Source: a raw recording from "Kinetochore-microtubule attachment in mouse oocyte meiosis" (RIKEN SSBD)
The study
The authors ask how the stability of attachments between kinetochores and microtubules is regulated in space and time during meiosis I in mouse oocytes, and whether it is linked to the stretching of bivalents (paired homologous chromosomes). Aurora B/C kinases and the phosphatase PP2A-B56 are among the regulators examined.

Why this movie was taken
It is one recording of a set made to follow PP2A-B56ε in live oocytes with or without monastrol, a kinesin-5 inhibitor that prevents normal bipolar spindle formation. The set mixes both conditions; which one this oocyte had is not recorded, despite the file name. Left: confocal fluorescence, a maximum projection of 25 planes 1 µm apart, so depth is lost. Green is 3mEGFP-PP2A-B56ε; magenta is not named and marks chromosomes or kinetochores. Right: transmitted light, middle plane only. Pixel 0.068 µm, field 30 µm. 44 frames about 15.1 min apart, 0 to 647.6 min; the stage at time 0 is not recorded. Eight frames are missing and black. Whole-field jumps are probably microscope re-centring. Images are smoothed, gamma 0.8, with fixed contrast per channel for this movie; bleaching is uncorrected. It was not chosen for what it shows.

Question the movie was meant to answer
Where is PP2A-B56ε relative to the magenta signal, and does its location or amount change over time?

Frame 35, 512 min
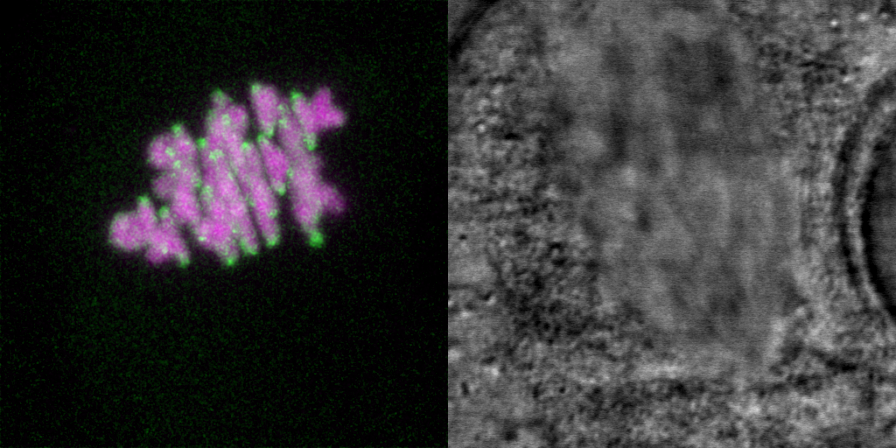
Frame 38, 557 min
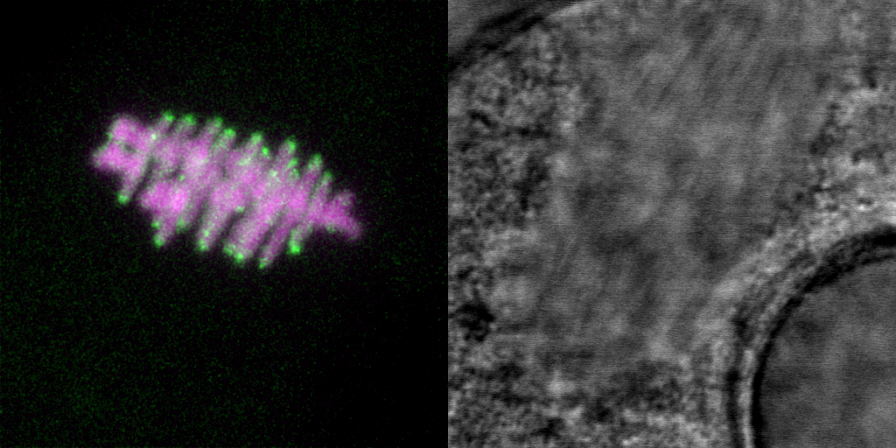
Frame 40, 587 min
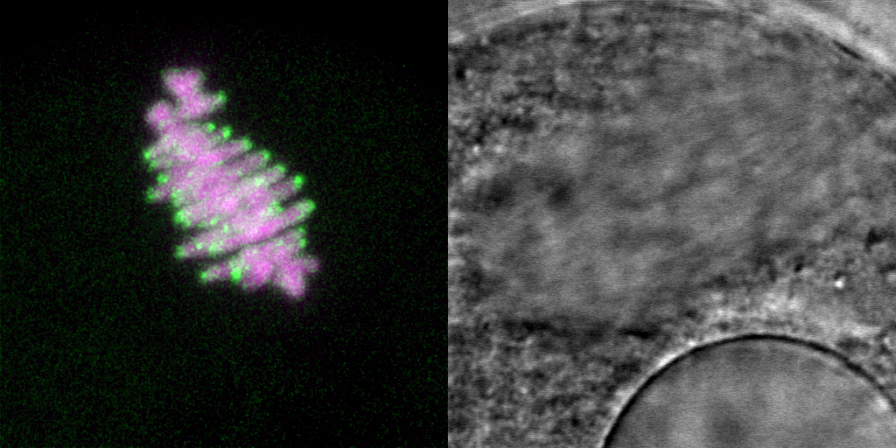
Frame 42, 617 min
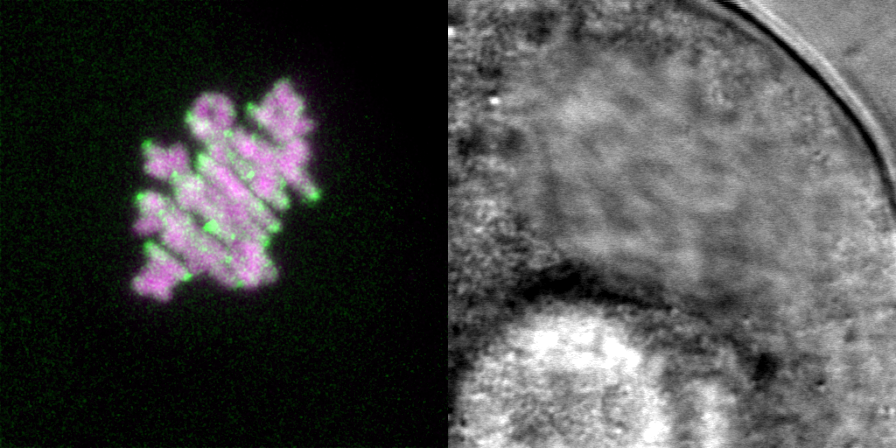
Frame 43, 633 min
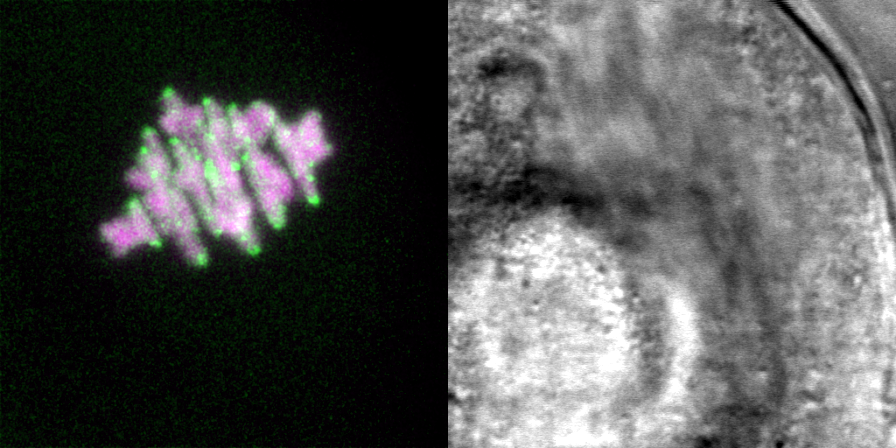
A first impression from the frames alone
The late PP2A-B56ε arm pool looks uneven: arms bulging out at the plate edges carry less than chromatin pulled along the spindle axis. Seen: once the diffuse arm signal has risen, the central rods look mixed in both markers, while sideways-projecting arms of edge bivalents stay dominated by the chromatin marker (edge bodies at 467-512 min, both ends at 527-542, the lobed end at 572-602, both ends at 648). The notes treated the arm pool as one quantity. Inference: PP2A may favour the kinetochore-to-chiasma segment, or chromatin under tension or within the spindle, and be scarcer on arms beyond the chiasma. Arm cohesion beyond the chiasma is what holds homologues together, so such a split would matter for their release. Alternatives: haze from crowded neighbours raises PP2A signal mid-band, or depth and shading affect the two wavelengths differently. The low ratio at both ends argues against shading by the inclusion alone.

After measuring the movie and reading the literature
Dim PP2A on edge arms may reflect projection
In flattened movies of two mouse eggs, chromosome arms bulging from the ends of the chromosome band show less PP2A-B56ε relative to chromatin than the rest of the band, but flattening a noisy stack over chromosomes of unequal depth could produce most of that difference.

The tests that would decide this cannot be run on projected movies: a ratio per voxel at matched depth, a control with two uniform chromatin labels, and a marker of chiasmata or Sgo2. The nearest negative control went against the claim: the band ends are already low in PP2A before the arm coat has formed.

What is seen is an intensity pattern. Once PP2A-B56ε coats the bivalents, bulging arms at the ends of the band have a lower PP2A:chromatin ratio than the rest. Without hand selection this holds in 12 of 12 readable frames here from frame 32 on, and 7 of 7 in L10, the only other movie with an arm coat. Two oocytes therefore show it; two others were too dim to test. Matching on chromatin brightness, lateral crowding and distance from foci leaves bulges at 0.71 in this oocyte (16 of 16 usable bulges) or 0.76 (11 of 12) on a broader crowding scale, and at 0.74-0.85 in L10 (3 of 4).

Much speaks for an origin in the imaging. In only 8 of 18 hand pairs is green lower while magenta is equal or higher, and in two pairs green is higher in the bulge. Kinetochore foci are dimmer at the ends too. Two haze models raise the bulges from 0.74 to 0.82 or 0.92 of expectation, and two isolated bivalents in frame 41 then show no deficit. Several profiles rise again toward the bulge end. Most tellingly, taking a maximum over many noisy planes favours places where chromatin is deep. A uniform pool simulated at about the measured noise yields 0.60-0.94 for a thin object relative to a deep one. The depths are assumed, and magenta would share part of the bias, so this shows sufficiency in size, not cause. Frames 36 and 38 contain drops that may exceed it, so a modest real deficit stays possible (about 30%).

The proposed biology, PP2A scarcer beyond the chiasma with consequences for homologue release, is untested inference: neither chiasmata nor tension were measured, and plate position is tied to crowding and depth. The growth of the gap over time does not help, since a pool-dependent projection effect would grow too.

The source abstract mentions kinetochore recruitment only; the paper was not available. The nearest work opened shows Sgol2 on bivalent arms, an arm pool tied to PP2A, being cleared toward metaphase I, without comparing arm segments in the passages read. What is left as new is a ratio pattern in two oocytes that projection may largely explain. Interest is low until raw stacks are examined.

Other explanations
1. A modest real shortage of PP2A-B56ε on compact end-of-plate arms, amplified by projection: about 30%. For: crowding-matched deficit, strong drops in frames 36 and 38. Against: all tests that could exclude projection are unavailable or went against it.
2. A real split at the chiasma: about 8%. For: ratio falls away from the rod in the nine profiles drawn. Against: several profiles rise again; chiasmata, Sgo2 and REC8 not imaged; isolated frame-41 bulges fit haze.
3. Loading by tension or position in the spindle: about 4%. Never separated from crowding or depth.
4. Lateral shading or the inclusion: about 3%; both band ends are low and the band rotates. Wavelength-dependent depth loss is not excluded and belongs with the projection account.

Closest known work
Nearest: PMC5457479 (passages opened). Same: Sgol2 lies along bivalent arms in mouse oocytes, an arm pool is associated with PP2A, and keeping Sgol2 on arms hinders chiasma resolution. Differs: their arm Sgol2 declines with time, and the passages read show no bulge/rod or proximal/distal split. Left as new: only the ratio difference between bulging end arms and the rest, not shown to be a protein difference.
PMC3816256 (passages opened): Sgol2-PP2A and centromeric protection; no such split in passages read.
PMC5612927 (passages opened): centromeric and pericentromeric Sgo2 pools.
PMC7072534 (passages opened): review, PP2A-B56 drawn as a gradient around the centromere; cites Yoshida 2015.
PMC7787666 and PMC6398977: abstracts only; B56 targeting in worm oocytes and between isoforms in mitosis.

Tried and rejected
Tests needed and not possible here: per-voxel ratio at matched depth, a two-label uniform chromatin control, and a chiasma, Sgo2 or REC8 marker. Early frames as a negative control came out against the claim. Hand-pair p values rejected, since the same bivalents recur. The residual picture in a check had too few pixels and is not used. The simulation assumes Poisson noise and chosen depths, so it shows the artefact is possible in size, not that it happened.

